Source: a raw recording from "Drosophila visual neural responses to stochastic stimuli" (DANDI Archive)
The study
The authors alter ion channel expression in single cell types of the fly's motion-detection circuit and ask how the timing of excitatory and inhibitory inputs to the direction-selective T4 and T5 cells relates to the speed tuning of motion detection. The amacrine cell CT1 is an inhibitory input to T4.

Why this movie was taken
It is one of many recordings collected to measure activity of circuit neurons in manipulated and control flies during visual stimulation; it was not chosen for what it shows and may be uneventful. A living female Drosophila carries RNAi against the calcium channel cacophony in CT1. CT1 in the optic lobe expresses GCaMP6f (brighter when calcium rises), imaged by two-photon at 930 nm. One grey fluorescence panel; no label names the structures or the neuropil layer. The clip covers the first 780 of 11577 raw frames, 4 averaged per frame: 195 frames, 0 to 59.69 s, assuming 13 Hz (the series header says 3 Hz, taken as an error). Averaging hides fast changes. What was shown during the clip is not stored. Stripes or uniform flicker are probably stray stimulus light. Frames appear already motion-corrected, so black margins and jumps can occur; one badly shifted raw frame was moved back. Smoothing 1 px, fixed contrast, enlarged 2x; scale unknown; orientation may be rotated or mirrored.

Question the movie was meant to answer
Does CT1 fluorescence change over time during the visual session in this RNAi fly, and if so where and how?

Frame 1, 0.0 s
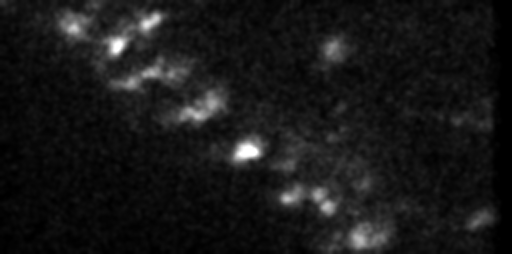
The cell is CT1, a single giant GABAergic amacrine neuron in each optic lobe. From other work, it sends a terminal into nearly every visual column, in medulla layer M10 and lobula layer Lo1. Thin neurites isolate these terminals electrically, so each works almost as its own local neuron: M10 terminals respond mainly to brightening and inhibit T4 dendrites, Lo1 terminals respond mainly to darkening and contact T5. The timing of that inhibition relative to excitation helps set which directions and speeds T4 and T5 prefer.

Here RNAi targets cacophony, the Cav2-type channel that admits calcium at presynaptic sites. The knockdown probably weakens depolarisation-driven calcium entry and GABA release, but its completeness is unknown, and GCaMP6f reports calcium rather than release or voltage.

At the start, CT1 shows discrete patches strung along an oblique band, with dark gaps between them and a few fainter patches to one side. This fits a row of columnar terminals cut by the imaging plane, though the layer cannot be identified. One patch in mid-band is much brighter than the elongated, dimmer ones beside it. That could mean higher calcium, more indicator or better focus; only changes over time can show activity.

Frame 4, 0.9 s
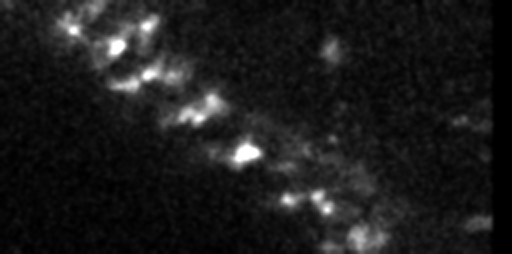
CT1's terminals along the band may have taken up calcium together at the very start. The elongated patches and the small cluster beyond the brightest terminal brighten within the first 0.3 s, then stay raised to 0.9 s with perhaps a slight decline. That speed suits GCaMP6f. Because the terminals are electrically isolated, a shared rise would more likely reflect input common to many columns, such as a full-field light change or scanning onset (a guess), than spread through CT1. If real, it would mean the cacophony knockdown leaves some calcium entry, through residual Cav2 or other channels.

A movement of the brain is an equally good explanation. The patches look sharper as well as brighter, faint neighbouring processes come into view, and the edge of the field moves at the same step. The isolated patch beside the band does not brighten, which argues against a uniform gain change but not against a tilt or focus shift. One step cannot separate these; a repeat without a shape change would favour calcium.

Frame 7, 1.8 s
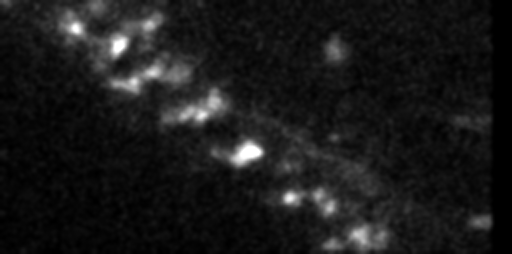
CT1's terminals show no second shared rise. The two elongated patches in mid-band lose their brightest spots by 1.2 s and then stay roughly level, with small reshuffling of bright points inside each. A fall within about 0.3 s is fast enough for calcium being cleared by pumps and buffers and read out by GCaMP6f, so it could be the tail of the earlier rise.

The dimming is not shared by all parts of the cell, though. While these spots fade, the faint tails at the ends of the lower elongated patch and the brightest terminal become clearer, and a thin strand running alongside the band comes into view. The strand is probably a CT1 neurite. Gains and losses side by side, with changing outlines, fit a slight shift of the imaging plane better than a calcium decline, and weaken the case that the first rise was activity. The brightest terminal appears steady, but it may be saturated, which would hide modest calcium changes.

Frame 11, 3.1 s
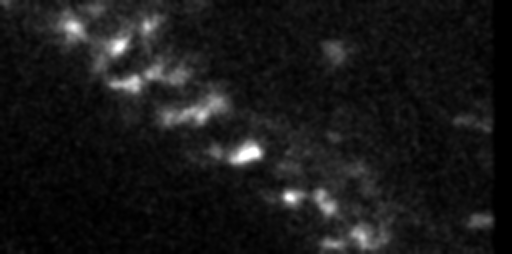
CT1 shows no new calcium event. Its terminals keep their relative brightness, and none rises and stays up. The elongated terminals in mid-band are slightly dimmer by 3.1 s, after the bright knob at one end of the lower one flattens at about 2.2 s. A slow fall in resting calcium could do this, but the thin strand beside the band also fades, partly returns at 2.5 s and is nearly lost by 3.1 s. The faint tail of the brightest terminal likewise joins and separates from it. A process that comes and goes while its neighbours hold steady is more likely moving through the focal plane, as the brain shifts slightly, than changing its calcium.

The quiet stretch fits a steady or absent stimulus, or calcium entry too weak to see after cacophony knockdown. Without stimulus timing or a control fly, this interval cannot separate them.

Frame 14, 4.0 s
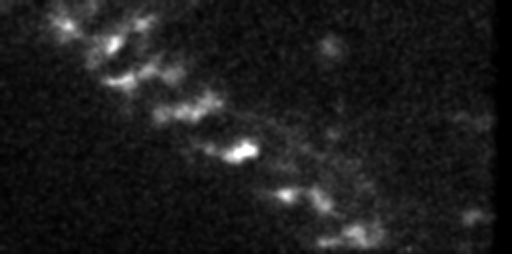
CT1's terminals dim together until 3.7 s, by about 13%, and regain most of that by 4.0 s, but this cannot be separated from movement. A dip and return within 0.6 s is not too fast for GCaMP6f, and a shared dip could reflect a brief loss of drive to many columns. But the terminals also change shape. The brightest one goes from a compact body to a two-lobed one, the upper elongated terminal breaks up and rejoins, and the isolated patch away from the band fades as well. The whole band also drifts, so the brain is probably moving through the focal plane.

At 4.0 s the dark tissue rises sharply and evenly across the field, which is probably stray light from the screen and marks the first visible stimulus change. With that light subtracted the band still gains about 9% over 3.7 s, so part of the recovery is CT1 fluorescence. The strand's return supports the earlier reading that it moves in and out of focus.

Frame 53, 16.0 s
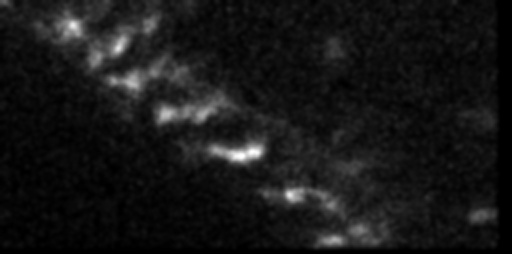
CT1's terminals come under a repeating light stimulus, and their clearest response is a brief shared dip that ends as the light arrives. Stray light fills the field for about 2 s at a time, from about 4.1, 8.2 and 12.4 s, a cycle of roughly 4.1 s. With that light subtracted, the band is 16% below its surrounding level at 8.0 s and 24 to 30% below at 11.7 to 12.0 s. It then overshoots by 11 to 13% at 8.6 and 12.6 s, and settles within about 0.3 to 0.6 s although the light stays on. So most of the sharp brightening at 12.6 s is recovery from the dip plus stray light, and the level at 15.1 s is the ordinary one, not a slow decay.

The dip keeps the outlines of the terminals and is weaker in the patches away from the band, which favours a calcium fall in many columns over a uniform change in gain. In other work CT1 answers a light step transiently, with ON responses in the medulla and OFF in the lobula [PMC7069908], so the overshoot would suit M10 terminals. But the fall begins up to 0.6 s before the light shows, so a preceding dark step or a small movement of the brain is also possible.

The lasting difference from 4.0 s develops mostly by about 6.5 s and is in shape: the brightest terminal becomes a longer curved bar and the elongated one above it becomes brightest at its opposite end. That fits a drifting focal plane, which then steadies, rather than altered resting calcium.

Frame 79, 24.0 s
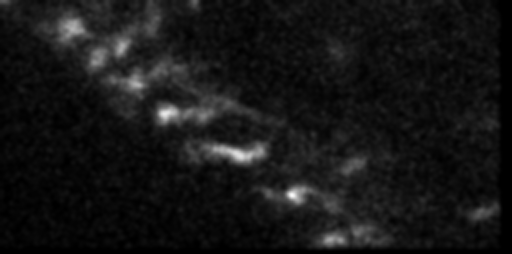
CT1's terminals go through two more light cycles, dipping before each light and overshooting briefly as it starts. The stray light returns from about 16.3 to 18.4 s and from 20.4 to 22.4 s, so the 4.1 s rhythm holds. The first of these dips is small, about 9% at 16.0 s, and the band overshoots by 13% at 16.6 s. The second is deeper: the band falls 27% by 20.0 s and, within nearly unchanged outlines, reaches 13% above its usual level at 20.6 s. Both overshoots are gone by the next one or two frames while the light is still on.

The terminals then hold one level through light and dark, with no burst when the light drops. The fluorescence after 22.5 s is therefore not a slow GCaMP6f tail, and the light does not hold calcium up. A transient at light onset without one at offset makes M10 terminals slightly more plausible than Lo1. At 24.0 s the band has fallen again by about 16%, as it did before earlier lights, rather than settling to rest.

The repeats at a fixed phase make chance movement unlikely, but movement tied to the stimulus would repeat too. If the changes are calcium, some stimulus-driven entry persists despite cacophony knockdown; its reduction cannot be judged from this fly alone. The side strand, already clear at 20.0 s, still fits small focus shifts.

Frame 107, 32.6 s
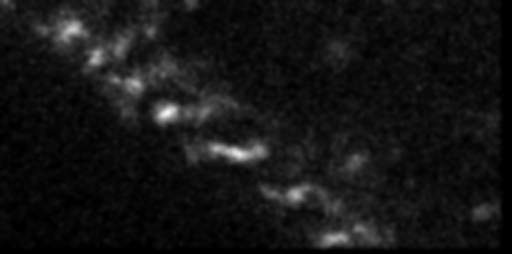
CT1's terminals dip together three times in this interval, and only two of the dips have been followed by light when it ends. They are 39% down at 24.3 s, about 22% at 28.0 to 28.3 s and 46% at 32.3 s, each about 4 s after the last. Stray light follows the first two, from about 24.5 to 26.7 s and 28.6 to 30.7 s, and the band overshoots by 10 to 13% at 24.6 to 24.9 and 28.9 s. The third dip arrives on the same beat and has largely recovered by 32.6 s, still about 11% low, with no light and no overshoot so far. The dip therefore does not need the light to have begun, while the overshoot may.

At 24.3 s the upper and mid-band terminals lose 35 to 59%, but the knot in the next lower terminal loses only 13% and the patches away from the band hardly change. A dip in excitation or detection would dim all of these alike. A shared fall in calcium, or a focus shift that spares the thicker structures, would not.

Movement is certain in part of this stretch. The knob of the elongated mid-band terminal swings between a bright, compact form at 28.9 s and a dimmer, stretched one at 29.5 and 31.1 s, with changed outlines around it. The dip at 32.3 s falls near this unsteady period and is the least well matched in shape, so movement may have deepened it. The terminals stay bright from 30.5 to 31.7 s after the light goes, but through these same swings, so this is not good evidence of slow calcium clearance.

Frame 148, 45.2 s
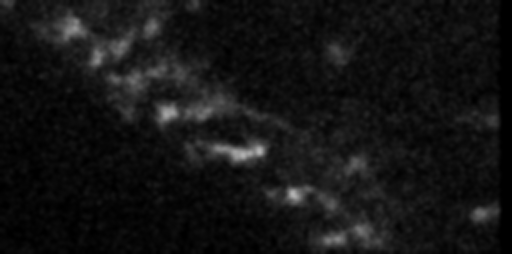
CT1's terminals return to their ordinary level and hold it, then dip together at the end without any stimulus light. The stray light does not reappear in these 12 s. From 32.6 s, when they were still recovering from the deep dip, the terminals climb back by about 35 to 36 s and then fluctuate by only about 6%. Their greater brightness at 41.2 to 44.6 s than at 32.6 s therefore reflects that low starting point, with at most a rise of several percent just before 44.6 s, and not sustained drive.

From 44.6 to 45.2 s the band loses about a third of its fluorescence. The upper terminals fall 38 to 48%, the mid-band ones 31 to 36%, the knot in the next lower terminal only about 16%, and the patches away from the band hold steady. This is the same pattern as in the dips before the lights, so it probably has the same cause, and that cause does not require a light step. Spontaneous movement of the brain becomes more likely as the cause of some dips; an unseen stimulus or a loss of input common to many columns is also possible. The fall is fast, though not too fast for GCaMP6f.

The dimmer terminals and clearer side strand at 45.2 s are a momentary state and not evidence of lower resting calcium.

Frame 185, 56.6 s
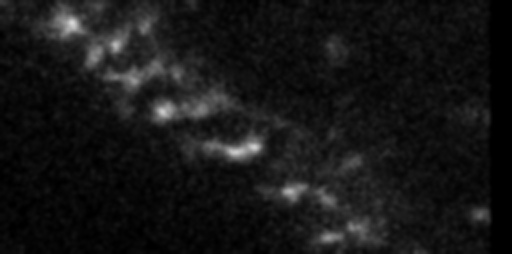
CT1's terminals recover from the dip within 0.6 s, then dip once more and recover as fast. By 45.8 s they are about 14% above their usual level; at 46.5 s they are about 35% below it; by 46.8 s they are nearly back. No stray light accompanies either change. The losses are again 37 to 49% in most band terminals but 15% or so in the knot of the lower terminal and less than 20% in the patches away from the band. Two dips 1.2 s apart, off the earlier 4 s beat, do not look like that stimulus. Brief movements in depth explain them well, though a loss of input shared by many columns cannot be ruled out.

After that the terminals stay near one level. They swell by about 10% between 51.4 and 53.5 s and sink again by 56.0 s. The swell is slow and small, and the dark tissue changes very little, so it could be weak calcium drive or a slow focus drift. It gives no support to a repeating brightening.

From 54.5 s the brain moves: the whole band shifts sideways, the knob becomes brightest at 55.1 to 55.7 s, and one upper terminal flares while its neighbour dims. Such swaps are explained more simply by movement than by local calcium in isolated terminals. The brighter upper terminals at 56.6 s than at 45.2 s only show that 45.2 s was a dip.

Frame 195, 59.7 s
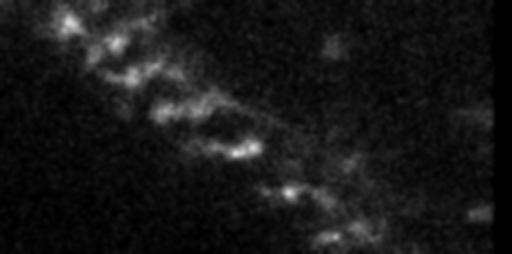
CT1 shows no lasting shared calcium rise as the clip ends. The band climbs by up to 18% from 56.6 to 58.8 s and is within about 6% of its starting level at 59.7 s, while the whole band is displaced sideways and only partly returns. The knob of the elongated mid-band terminal swings between a compact bright form, clearest at 58.8 s, and a stretched dimmer one at 57.2 and 59.7 s. The rest of that terminal breaks into beads and rejoins, and the side strand comes and goes. Such exchanges within a second fit the brain moving better than calcium changes in single terminals. No stimulus light is seen, so this stretch does not test a visual response.

Over the minute, the pattern most closely tied to the stimulus was a brief shared dip just before each of the lights from 8 to 29 s, most clearly from 12 s on, followed by an overshoot of about 10 to 13% as the light came on. The dip also came once on the beat without light at 32.3 s, and off the beat at 45.2 and 46.5 s. Some calcium entry therefore possibly survives cacophony knockdown, but stimulus-linked movement could mimic this; how much entry was lost needs matched control flies and stimulus times.

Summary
CT1 is a single GABAergic amacrine neuron whose nearly isolated columnar terminals inhibit T4 and contact T5; the cacophony knockdown should weaken calcium entry there. Several terminals lie along one band, in an unidentified layer. They brightened together by nearly half in the first 0.3 s, with a change of shape, then sank over about 4 s while the focal plane drifted; the plane steadied by about 6.5 s. Stray stimulus light came on seven times for about 2 s, every 4.1 s, from 4.1 to 30.7 s, and then stopped. Just before or at each of the six lights from 8 s on, the terminals dipped together (9 to 39%), then overshot by 10 to 13% as the light came on and settled within about 0.6 s. They showed no clear sustained change in the light and no burst at its end. A dip of 46% came on the same beat at 32.3 s without light, and dips of about 27 and 35% came at 45.2 and 46.5 s off the beat. The brain moved most at 28.6 to 32.5 s and after 54.5 s.

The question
Partly answered. CT1 fluorescence does change with the visual stimulus: it shows shared dips and small overshoots, in most band terminals and much less in the patches beside the band, tied to the start of each light. Chance is unlikely, since the dips lined up with this phase of the cycle better than with any other. The uneven distribution argues against a uniform change in excitation or detection. In other work CT1 responds transiently to light steps, with ON responses in the medulla and OFF in the lobula [PMC7069908], and in Lo1 it is excited by dark bars and reduced by bright ones [PMC8371135]. The overshoot at light onset therefore slightly favours M10, and calcium is possible to probable for it. For the dips it is only possible: they start up to 0.6 s before the light is seen, recover within about 0.3 to 0.6 s, and recur without light, so movement in depth could cause them.

If they are calcium, some stimulus-driven entry survives the cacophony knockdown. How much was lost cannot be told. Brief shared dips of 20 to 30% also occur in two control flies, so the dips are not peculiar to the RNAi. One control fly shows shared rises of about 45%, but one of two other RNAi flies also shows rises of about 40% lasting seconds, and the stimuli, layers and session times were not matched. Band fluorescence fell by about 15% between roughly 7-16 and 47-56 s, mainly in the lower terminals, which bleaching or focus could explain; no lasting calcium change is established.

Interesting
1. The dip at 32.3 s fell on the beat after the last light and had no overshoot by 32.6 s. The dip may mark a stimulus event that sheds no stray light, such as a dark step, or a movement of the fly tied to the stimulus; the overshoot may need the light. One case only, close to an unsteady period. Test with stimulus times, unaveraged frames and a calcium-insensitive red marker in CT1.

2. The same structures were spared in the deeper dips: the knot in the terminal below the brightest one lost only 11 to 16% while most terminals lost 25 to 65%. Its calcium may be driven less by the shared input, or it may be thick enough in depth to stay in focus. Volume imaging with a red marker would separate these. The thin strand beside the band, probably a CT1 neurite, could be traced in the same volume.

3. The isolated patch away from the band lost about 60% of its fluorescence in the first 6 to 7 s and never recovered, while band terminals persisted. It could be a compartment with different calcium handling, but a focus change is likelier, since the terminals changed shape over the same seconds. Imaging several depths, then comparing light responses there and in the band, would tell.

